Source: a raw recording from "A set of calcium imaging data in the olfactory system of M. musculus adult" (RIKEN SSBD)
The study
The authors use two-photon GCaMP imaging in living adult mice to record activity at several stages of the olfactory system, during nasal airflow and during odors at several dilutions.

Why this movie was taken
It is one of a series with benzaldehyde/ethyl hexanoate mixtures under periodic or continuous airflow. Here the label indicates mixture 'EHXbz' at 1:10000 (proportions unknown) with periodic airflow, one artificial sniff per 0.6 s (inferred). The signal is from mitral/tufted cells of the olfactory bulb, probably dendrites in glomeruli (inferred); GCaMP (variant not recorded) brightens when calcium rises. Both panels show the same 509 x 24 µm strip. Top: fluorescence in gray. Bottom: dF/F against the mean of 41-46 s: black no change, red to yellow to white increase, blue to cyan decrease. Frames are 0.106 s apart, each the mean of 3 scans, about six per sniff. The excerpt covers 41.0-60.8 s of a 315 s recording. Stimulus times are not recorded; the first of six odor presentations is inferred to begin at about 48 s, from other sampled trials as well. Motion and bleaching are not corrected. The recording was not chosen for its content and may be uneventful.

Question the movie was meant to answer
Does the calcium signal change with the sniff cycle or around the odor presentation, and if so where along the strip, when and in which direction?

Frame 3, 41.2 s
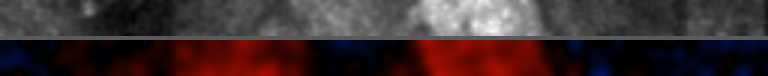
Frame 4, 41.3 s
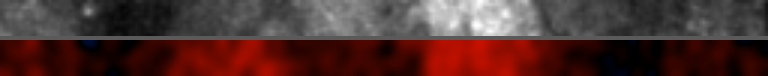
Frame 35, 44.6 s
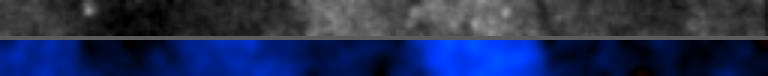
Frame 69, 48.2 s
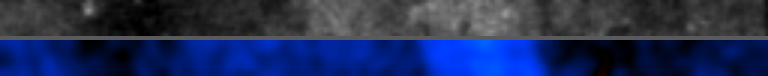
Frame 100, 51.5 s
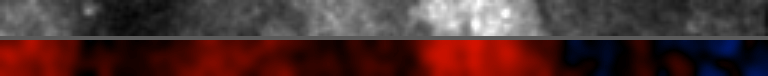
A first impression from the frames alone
Two airflow phase classes: the neuropil between the domains seems to share the late phase, and both late regions are odor-excited. Frames: at 42.1 and 42.7 s the neuropil between the domains is above average together with the tissue past the dense patch, while the dense patch, second domain and far end are below. At 51.7 s a weaker version of the same split appears. At 48.3 s, on the upstroke, the neuropil between is still low while the second domain is already near or slightly above average. The notes assign a delay only to tissue past the dense patch. Inference: airflow divides the strip into early regions (far end, second domain, dense patch) and late ones (between, past the edge). Both late regions are later excited by odor and two of the three early ones are suppressed. Airflow phase might therefore reflect receptor or inhibitory properties that also shape the sign of the odor response. The far end breaks the rule.

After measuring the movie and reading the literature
Neighbouring smell-map patches lag airflow by differing amounts
In one field of one mouse's smell centre, the tissue between two early-brightening patches brightened about 45 milliseconds later than its dense neighbour in 13 of 14 stretches of sniffing, but the delays form a graded series and do not show that timing decides whether an odor excites or quiets a patch.

Against the claim first: the idea that airflow phase sets odor sign cannot be tested in one field, and what is here does not support it. Three early compartments (one excited, two suppressed) and three late ones (all excited) give Fisher p = 0.4. The early far end is strongly excited in both periodic trials (+125%, +186%), and the second domain changes by -26% with one mixture but only -6% with the other. Phase is confounded with strength: early regions are modulated by about 30%, late ones by about 10%.

The lag itself is real. The tissue between the domains follows the dense patch by 42 ms (26-55) here and 48 ms (39-60) in the other periodic movie, in 13 of 14 three-sniff windows. Lags are plateaus stepping at compartment borders, appear in both display panels, and largely vanish in both continuous-flow movies.

There is no single late class. Lags run from -19 ms in the second domain through 47 ms between to 114-120 ms in the latest tissue past the patch; the far part is later than between in 14 of 14 windows. Nearest tissue past the edge differs from between clearly in one movie and not in the other, and one lag moved from 59 to 109 ms across the odor. Single frames are weak evidence: the full split occurs in 11 of 148 frames here, 6 of 148 in the replicate and 9 of 148 under continuous flow.

Could the processing have made it? Averaging three scans and sampling six frames per sniff blur all regions equally, so cannot create lags between them, but they do make individual frames misleading. Display gamma and offset hardly affect phase; clipping makes odor amplitudes approximate. Single-plane imaging can mix out-of-focus light: the between signal can be written as 0.2 patch plus 0.3 late waveform, and a test of this was inconclusive, with one of four movies matching it. Small sniff-locked motion is possible but should act at edges. The excerpt holds one of six odor presentations, so repeatability across presentations is untested.

Best reading: several glomeruli (inferred) with individual airflow strength and delay; mechanism untested. The nearest paper opened, PMC13116878, already describes glomerulus-specific airflow drive, and inhalation latencies are known to vary by glomerulus and odor. The probable source, Iwata 2017, could not be read and may show these phases. Only this field's lag values are left as new.

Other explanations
1) Mixed signals (about 30%, partial): the between waveform equals 0.20 x patch + 0.31 x far-part waveform in main, 0.19 and 0.34 in other2, so early out-of-focus light could pull a later unit forward. Test with non-rhythmic fluctuations: slope of between on patch is -0.06 [-0.49,0.49] main, -0.06 [-0.44,0.40] other2, 0.20 [0.04,0.39] in _19, -0.04 [-0.26,0.17] in _17. Three of four show none but are too wide to exclude 0.2 (except _17), and _19 agrees with 0.2. Inconclusive.
2) Scan time (<2%): one scan is about 35 ms; lags reach 120 ms and are not monotonic in x.
3) Brain motion (about 5%): sniff-locked shifts are 0.2-0.4 display px at the bright spot and 0.7-0.8 px at the patch border, so some motion is possible, though the border figure is contaminated by brightness change. Uniform interior lags argue against it.
4) Slower decay in weak compartments (about 20% as part of the cause): one low-pass giving 45 ms would reduce amplitude only slightly, not 3.5-fold (inference).
5) Amplitude instead of phase for odor sign: strong airflow activity can be lost. The patch falls -50% in periodic but -13 to -15% in continuous flow. Against a pure loss of rhythm: it goes below its sniff trough, 0.46 versus 0.64. The far end breaks this rule as well.

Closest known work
Nearest opened: PMC13116878 (passages read). It says, citing Carey and Iwata, that about 50% of glomeruli respond to airflow at OSN axons and mitral dendrites do so in 80%, with amplitude differing between glomeruli. Same: glomerulus-specific airflow drive. Differs: no phases or odor sign in what I read. Left as new: only the measured lags of this field.
PMC6597857 (passages read): artificial inhalation, M/T imaging; diverse latencies; latency and polarity do not map simply on cell class; some clean-air suppression. No airflow phase versus odor sign in what I read.
PMC8059884 (passages read): glomerulus- and odor-specific inhalation latencies; MT suppression usually matches reduced glutamate input.
PMC3610170 (passages read): breathing modulation without odor, attributed to airflow.
PMC3432043 (passages read): respiration-locked pattern types in rat M/T cells, sometimes changed by odor.
PMC12236928 (passages read): early- and late-activated glomeruli within a sniff, for odors and not for plain airflow; mitral/tufted cells of later glomeruli are mostly inhibited early in the odor.
Iwata 2017: not opened; probably closest.

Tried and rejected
Counting split frames: rejected, as a continuous-flow movie gives as many. Odor onset order: between starts one frame after tissue past the edge in main (48.95 versus 48.84 s) but in the same frame in other2, if anything opposite to airflow order; too coarse at 0.106 s. Leak test by residual fluctuations: inconclusive. A check stopped before its motion test, redone; a check was a syntax error, redone in a check. My first draft said the lag was positive in every window; with other windows it is 13 of 14. Saturation without odor is negligible and no repeated frames were found. Ten searches found no paper testing airflow phase against odor sign; limited to open text.

